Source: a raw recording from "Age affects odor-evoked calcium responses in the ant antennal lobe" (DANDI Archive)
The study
The authors image odour-evoked calcium signals in the antennal lobe of living clonal raider ants (Ooceraea biroi), asking whether odour coding differs between two-week-old, nurse-like ants and two-month-old, forager-like ants. The ants received five general odorants, two alarm pheromones or paraffin oil solvent; odorants were used at 3% or 48%.

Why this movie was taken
It is one recording of many in that comparison, not chosen for what it shows. A 60-day-old worker received 48% ethylpyrazine, a general odorant, triggered from 2.4 to 7.4 s. GCaMP6s (brighter when calcium rises) is in Orco-positive olfactory sensory axons in the glomeruli. Right antennal lobe; up is lateral, right is anterior. Top row: mean of 4 planes 25-70 µm deep; bottom row: mean of 4 planes 85-130 µm deep. Left: fluorescence; right: change from the mean of the first 3 volumes (dark grey none, brighter a rise, black a fall). 40 volumes, 1.21 s apart, 0-47.18 s; 0.385 µm per pixel. Only 8 of 33 planes are used, so some glomeruli are missed. Volumes are aligned in x and y only: depth shifts can cause flicker or mottling, and bleaching can cause slow dimming. Rows have separate fluorescence contrasts.

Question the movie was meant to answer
Does calcium in the glomeruli change around the ethylpyrazine stimulus in this older ant, and if so where, when and for how long?

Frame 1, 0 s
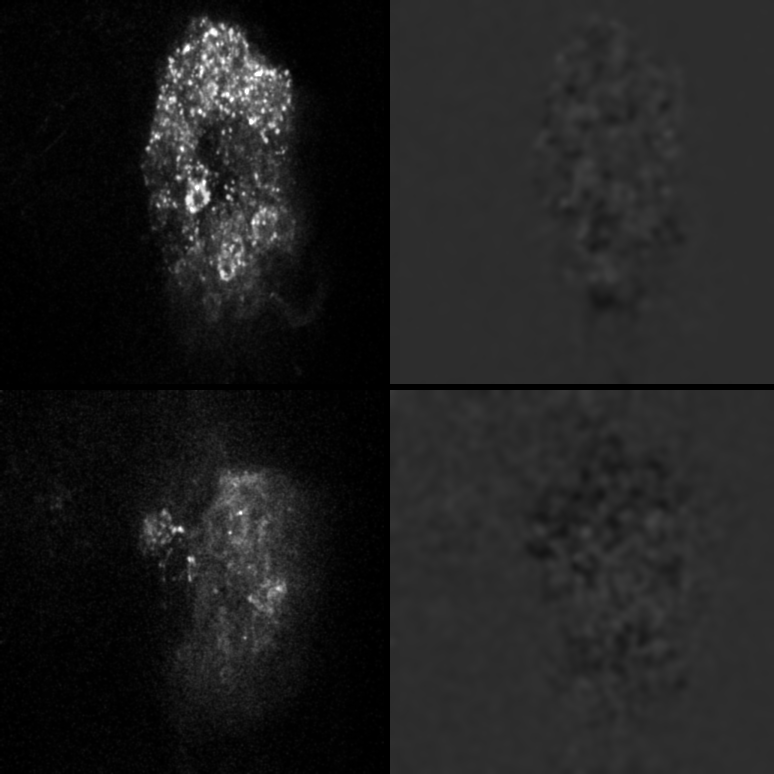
This is the right antennal lobe of a 60-day-old worker, where olfactory sensory axons from the antenna end in glomeruli. In insects generally, axons carrying the same receptor converge on one glomerulus; odour binding opens receptor-Orco channels, and the resulting spikes let calcium into the terminals, where it drives transmitter release onto projection neurons and local interneurons. GCaMP6s reports that presynaptic calcium, so the experiment asks which receptor channels ethylpyrazine recruits once its trigger begins at 2.4 s, and for how long.

The axons are now in their pre-odour state. In the shallow planes their terminals form densely punctate neuropil, richest laterally, around a darker core that probably holds few labelled terminals. Several medial glomeruli stand out with brighter rims, consistent with sensory endings concentrated at the glomerular edge. Deeper, labelling is fainter and more diffuse, with one compact cluster at the posterior edge and a brighter patch anteriorly. Resting brightness mixes indicator level, axon density and baseline calcium, so these bright glomeruli need not be more active. The change maps show only fine mottling at both depths, slightly dark in the deep planes; because this volume belongs to its own baseline, that is probably noise or slight depth shift, and no glomerulus is distinctly activated.

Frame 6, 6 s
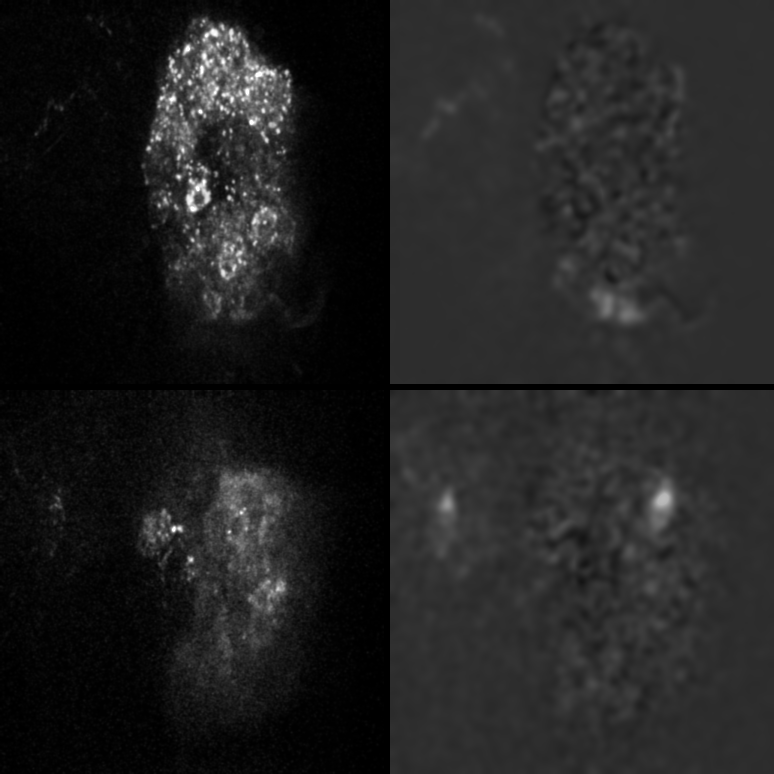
A small set of receptor channels now appears to respond: presynaptic calcium rises by about half in one compact, glomerulus-sized spot at the anterolateral side of the deep neuropil. It was absent at 5 s and is clear at 6 s, while the trigger is on. The lag of about 3 s probably includes odour delivery to the antenna, plus GCaMP6s rise time and volume spacing. This restriction fits ethylpyrazine opening receptor-Orco channels in few sensory neuron types; the brightly labelled resting glomeruli show no clear rise, so resting brightness did not predict recruitment.

Thin beaded processes posterior to the lobe, and a deep spot near them, brighten one volume earlier, at 5 s, and rise further at 6 s. The deep neuropil keeps its pattern meanwhile, so stimulus-locked activity explains this better than tissue moving. The same structures brighten at 5 s when this ant receives isopropanol, so the signal is not specific to ethylpyrazine; the identity of these fibres is unknown.

Medial shallow glomeruli also brighten at 5-6 s, but their outlines sharpen and a weaker rise preceded odour at 2 s, so a depth shift could explain this.

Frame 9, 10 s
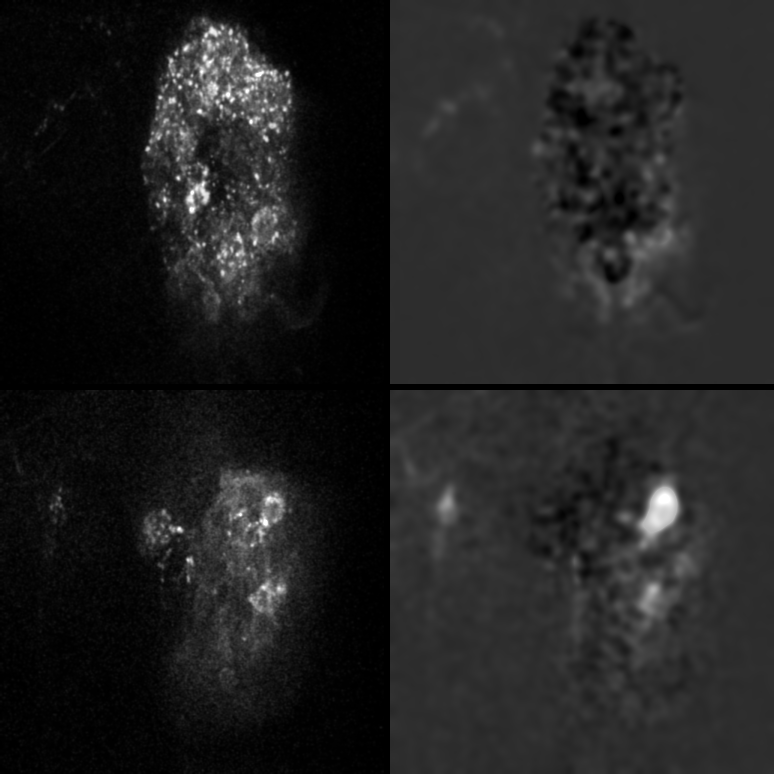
The responding sensory axons keep loading calcium after the trigger ends at 7.4 s. The deep anterolateral glomerulus brightens at every volume from 6 to 10 s, reaching almost three times its baseline, when its terminals stand out as a bright rim in the raw fluorescence. Slow GCaMP6s decay would prolong a signal but not keep raising it, so odour probably lingers at the antenna and continues to drive these neurons, or they keep firing after it has gone. The tail running posteromedially from the glomerulus may be its incoming axons.

A second, weaker rise emerges from 8 s in the bright anterior patch of the deep neuropil, so resting brightness does not exclude recruitment; a less sensitive receptor channel is possible.

The processes and spot posterior to the lobe peak at about 7 s and then begin to fall while the glomerulus still climbs. They follow the stimulus more briefly than the glomerulus does, which suggests a separate event outside the lobe rather than displaced tissue.

The medial shallow brightening fades from 7 s, and at 10 s the shallow neuropil breaks into darker and brighter patches with almost no net change while its glomerular outlines shift. That favours a depth shift over inhibition of the terminals, and makes the second site less certain.

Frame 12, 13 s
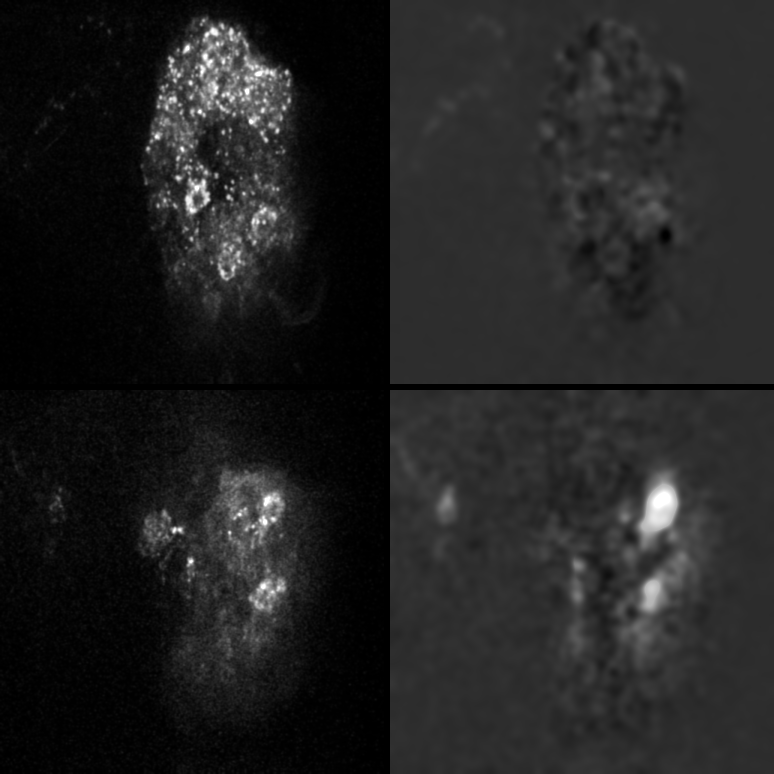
The most strongly driven sensory axons load calcium a little further and then level off while a second glomerulus catches up. The deep anterolateral glomerulus climbs from about 190% above baseline at 10 s to about 220% by 11-12 s and stays there at 13 s, more than 5 s after the trigger ended, although its core is close to the top of the display range, which could hide a small further rise. With no decay, continued receptor activation by residual ethylpyrazine remains the likeliest explanation; prolonged firing after odour removal is also possible.

The weaker anterior site strengthens from about 50% at 10 s to 80% by 12-13 s while the shallow mottling largely lifts by 11 s. This different time course makes a real, slower response more likely, although the glomerulus's changing outline leaves some depth shift possible.

The processes posterior to the lobe are already losing calcium signal, so the sustained state is not shared by everything that responded. A thin streak at the posterior edge of the deep neuropil brightens by 12-13 s, perhaps axons or tissue entering the planes. The shallow glomeruli only flicker from volume to volume, showing no sustained recruitment.

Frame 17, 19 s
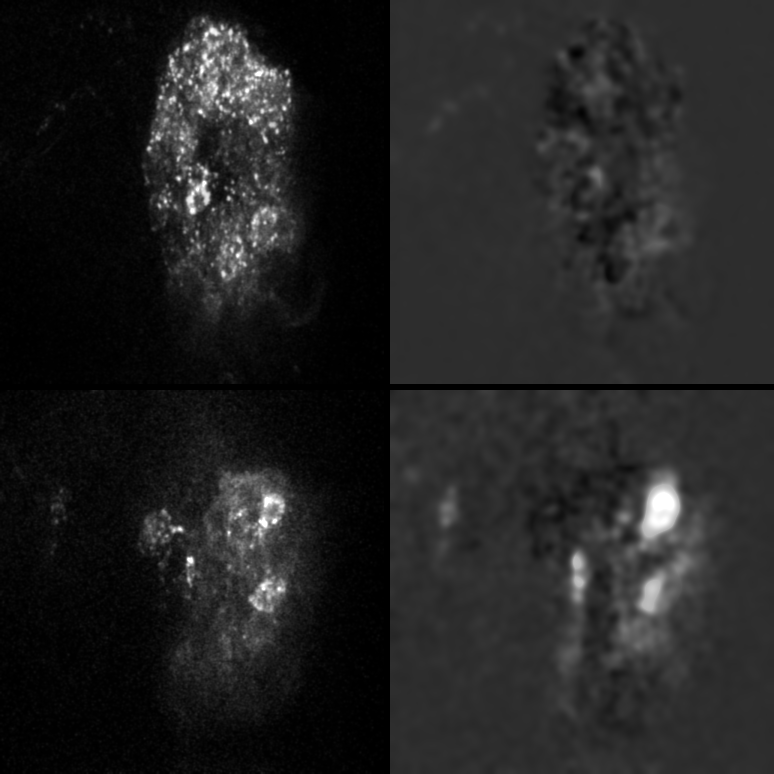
The anterolateral sensory terminals load slightly more calcium almost 12 s after the trigger ended, climbing slowly from about 220% above baseline at 13 s to 240% at 19 s. GCaMP6s usually decays over a few seconds at most, so indicator kinetics alone cannot explain this; the axons are probably still being driven by residual ethylpyrazine, or firing persistently. Adaptation of the receptor neurons cannot be judged from this signal, because in Drosophila terminal calcium stays high during long stimulation while antennal firing adapts [PMC6581506]. The anterior glomerulus also holds its weaker rise through every volume while the shallow mottling fluctuates, further supporting real recruitment of a second receptor channel.

The posterior-edge streak brightens mainly at 18-19 s, when its puncta also stand out in raw fluorescence. Its late onset, thin shape and neighbouring dark band suggest tissue moving in depth more than an odour response, and it also brightens late when this ant receives isopropanol. The processes and spot posterior to the lobe continue to weaken, and the shallow glomeruli still show only changing bright and dark edges.

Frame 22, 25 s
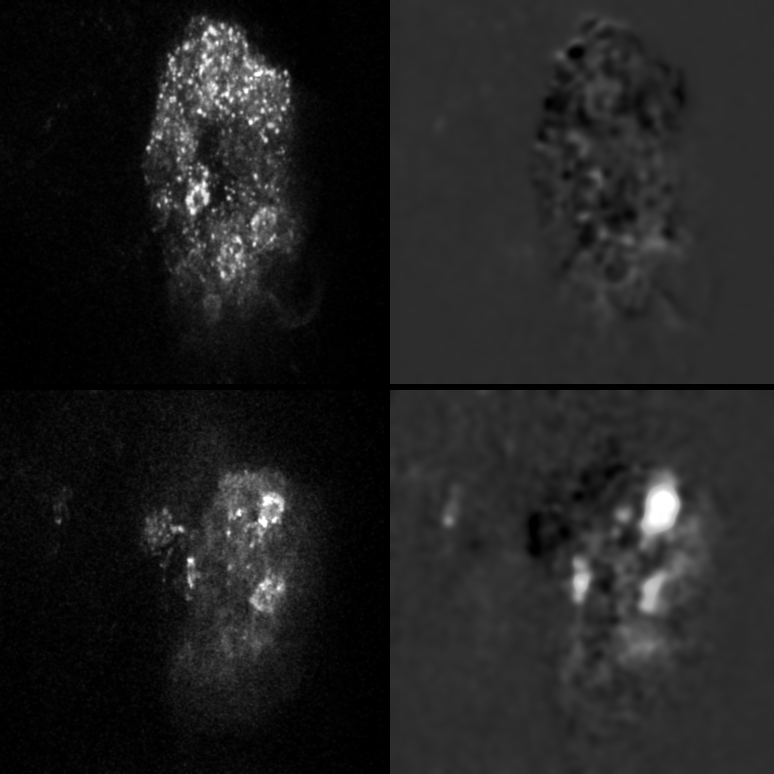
The two deep glomeruli are still in a sustained presynaptic calcium state, with no visible recovery almost 18 s after the trigger ended. The anterolateral terminals have stopped climbing and stay near the top of the display range in every volume, so continued drive by residual ethylpyrazine or persistent firing remains likely, though a modest rise or fall would be hidden. The anterior glomerulus also holds its weaker rise. Its signal remains an elongated band rather than filling the glomerulus, so a lasting depth shift may contribute alongside real activity.

A faint, diffuse patch medial to the anterior glomerulus is brightest at 22 s and weaker at 24-25 s; it fluctuates between volumes and is not yet a convincing third response. The processes posterior to the lobe have nearly returned to baseline, in contrast to the two glomeruli. The posterior-edge streak persists and changes shape slightly. The compact posterior cluster darkens at 21 and 25 s but much less between, which fits tissue movement better than steady inhibition. Shallow glomeruli again show only shifting mottling, with no sustained recruitment.

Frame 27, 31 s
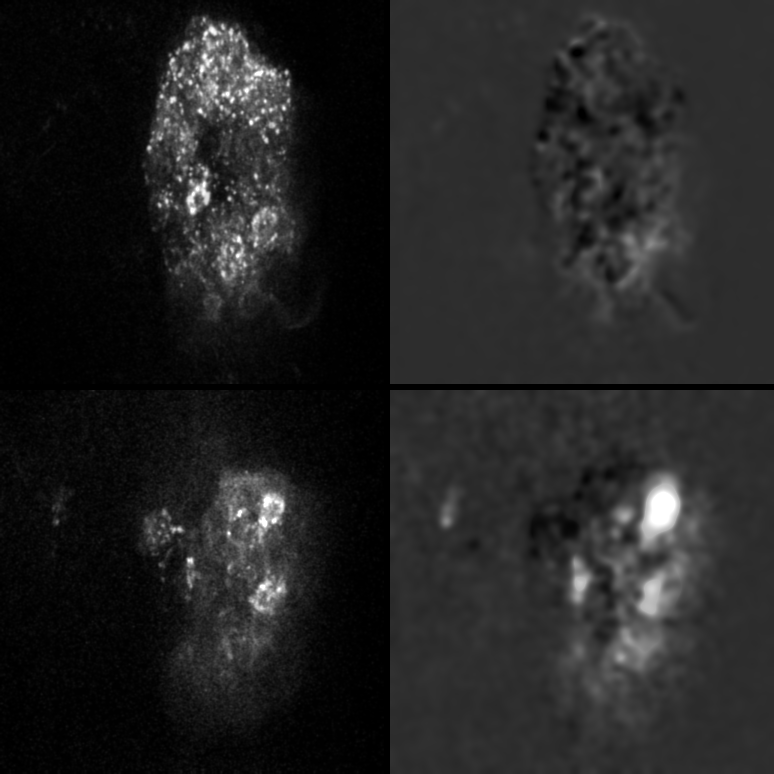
The strongly driven anterolateral terminals still show no recovery about 24 s after the trigger ended, and the anterior glomerulus also keeps its weaker calcium rise. Both span every volume, so the sustained presynaptic state continues. Residual ethylpyrazine still driving the receptors, or persistent firing, remains the likely cause, but the near-saturated display could hide a partial decline in the stronger glomerulus.

At 31 s the anterior rise fills more of its glomerulus and the diffuse patch medial to it reaches its brightest level in this interval. That patch had weakened at 28-29 s, and the dark posterior cluster lightens somewhat at 31 s, so a shared depth shift explains this at least as well as a late third response. Likewise, medial shallow glomeruli brighten at 27 s but mostly lose this by 28 s, too brief to count as recruitment. A faint anteromedial shallow rise lasts longer, beside dark edges that suggest displacement. The posterior-edge streak persists without following the odour.

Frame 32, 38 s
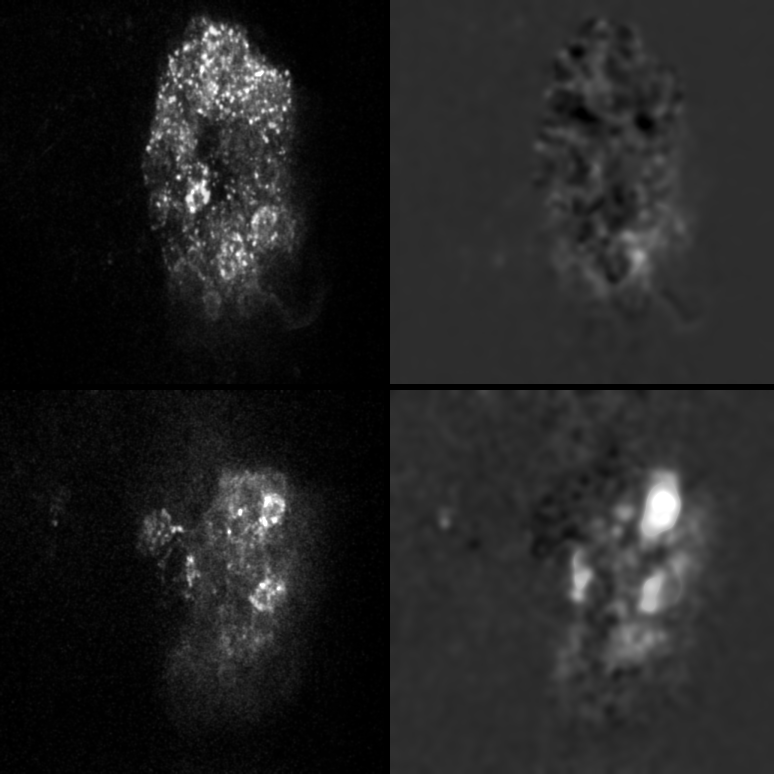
The anterolateral sensory axons still hold their calcium some 30 s after the trigger ended. Their glomerulus is by far the strongest site. Its saturated core shrinks from 34 s to a minimum at 36 s but has partly recovered by 38 s, and the raised area around it does not shrink, so a small depth shift explains the dip better than terminals unloading calcium. Neither clearance of ethylpyrazine nor adaptation is visible here.

The anterior glomerulus keeps its weaker rise in every volume, at close to 90% above baseline. The diffuse patch medial to it now also lasts through every volume, at about 35-40%. Such slow strengthening, long after the odour and without a clear onset, could be a late third response or gradual depth drift.

The separate posterior spot is almost back at baseline by 38 s while the posterior-edge streak persists, so these two do not share one time course; neither follows the main response. Medial shallow glomeruli brighten at 35 s and lose it by 36 s, which is too brief for recruitment and fits tissue movement.

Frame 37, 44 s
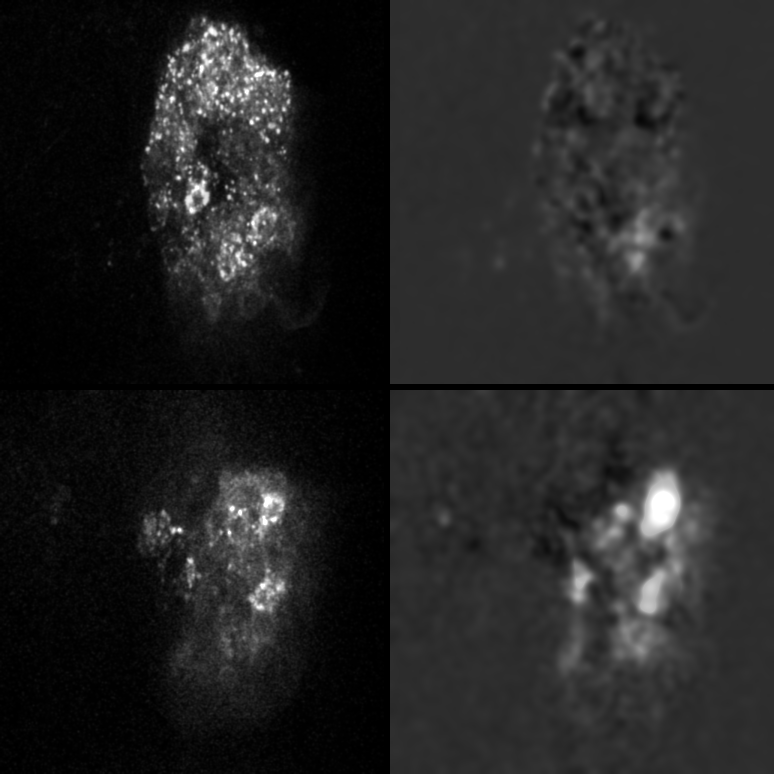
The anterolateral sensory terminals are still loaded with calcium more than 36 s after the trigger ended. Their glomerulus shows no decline from 38 to 44 s, so whatever drives it, lingering odour or persistent firing, is not visibly weakening. The anterior glomerulus also keeps its weaker, band-shaped rise.

Just posterior to the strong glomerulus, a few small puncta that were already weakly raised brighten in a step at 41 s and remain so at 44 s, when they also stand out in raw fluorescence. Late recruitment of other axons is possible, but so abrupt and late a step, beside shifting dark patches, fits labelled terminals moving into the planes better.

Medial shallow glomeruli brighten sharply at 41 s and lose most of it by 44 s, again too brief for recruitment. The diffuse deep medial patch persists but also jumps at 41 s and falls back, so part of it at least follows movement, and a third response remains unproven.

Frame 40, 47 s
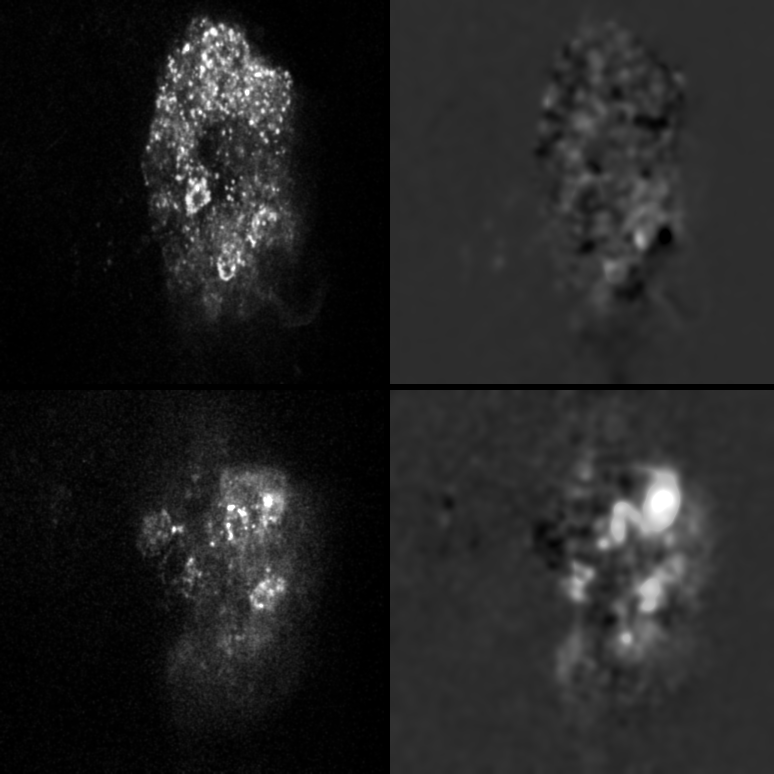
The anterolateral sensory terminals remain loaded with calcium at the end of the recording, almost 40 s after the trigger ended, so recovery is never seen. Their signal dips by roughly a tenth in the last volume, but the raw outline also changes, so unloading cannot be separated from a depth shift. The anterior glomerulus keeps its weaker rise, now more fragmented.

The puncta posterior to the strong glomerulus brighten at 46 s and join it through a curved strand by 47 s. This could be a calcium-loaded axon bundle supplying that glomerulus, but movement into the planes probably reveals it, because shallow glomeruli and the deep dark patches change outline together. The spot posterior to the lobe, which responded early, is back at or just below baseline. Medial shallow brightening at 45 s is largely gone by 47 s.

Overall, ethylpyrazine appears to recruit one strong and one weaker, less certain deep channel, with a shorter, less specific signal outside the lobe. Lingering odour or persistent firing could sustain the glomeruli; this recording cannot tell which, nor whether age matters.

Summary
Olfactory sensory axons carry odour signals from the antenna to the glomeruli, where spikes admit calcium and drive transmitter release; GCaMP6s reports this presynaptic calcium. Before odour, no glomerulus was distinctly active. During the 2.4-7.4 s trigger, terminals in one deep anterolateral glomerulus loaded calcium, clearly by 6 s. They rose steeply to about 11 s, then slowly to about 22 s, and stayed high to 47 s with only brief dips. A deep anterior glomerulus, already bright at rest, rose more weakly from 8 s, levelled at about 80% by 12-13 s and also persisted. This sparse pattern fits ethylpyrazine activating few receptor channels strongly. Lingering odour or persistent firing probably sustained it, since GCaMP6s decay alone is too fast. Thin processes and a spot posterior to the lobe behaved differently: they brightened at 5 s, peaked at about 7 s and faded over the next 15-35 s. Shallow glomeruli showed changing outlines and brief or patchy changes, but no convincing recruitment. Displacement alone poorly explains the main response: in this ant's other ethylpyrazine recording the same site also rises at 6 s and stays high to 47 s.

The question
Partly answered. Calcium clearly rises in one deep anterolateral glomerulus: absent at 0 and 5 s, clear at 6 s, about 190% above baseline at 10 s, near 250% by 22-25 s and still high at 38 and 47 s. Where and when it starts are therefore clear, but its duration is only known to exceed 40 s, because recovery is never seen and display saturation hides modest changes. Two other older ants given ethylpyrazine also show a deep anterolateral rise, lasting to 47 s in one and falling by about half in the other. In this ant, isopropanol is accompanied by a much weaker rise at the same site (about 55%), so the channel may not be exclusive to ethylpyrazine. The anterior glomerulus probably responds too, from 8 s (10, 25, 38 and 47 s), although its band shape leaves some depth shift possible. A diffuse medial patch, late puncta beside the strong glomerulus and a posterior-edge streak remain unproven; the streak also brightens late in this ant's isopropanol recording. Omitted planes may hold other responders, and older ants alone cannot show an age effect.

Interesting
1. The anterolateral terminals keep their calcium almost 40 s after the trigger ended. Lingering odour or persistent firing could explain this; I am confident of the persistence, not its cause. It does not show that the receptors fail to adapt, because in Drosophila terminal calcium can stay high during long stimulation while antennal firing adapts [PMC6581506]. Photoionisation measurements at the antenna, antennal recordings and longer imaging at 3% and 48% would separate them.

2. The anterior glomerulus rises later and more weakly than the anterolateral one. Its receptor may be less sensitive, or local inhibition may slow its terminals. I am moderately sure of the order, less so that it is neural or selective, since smaller rises of about 35-45% appear there in this ant's second ethylpyrazine and isopropanol recordings. Faster imaging of all planes, a dose series and GABA-receptor block would test this.

3. The processes posterior to the lobe respond before any glomerulus and recover while the glomeruli stay loaded. They do the same with isopropanol, so they may report air flow, arousal or any odour rather than ethylpyrazine. I am confident of the timing, unsure what the fibres are. Solvent and clean-air trials, and tracing the labelled fibres, would decide.

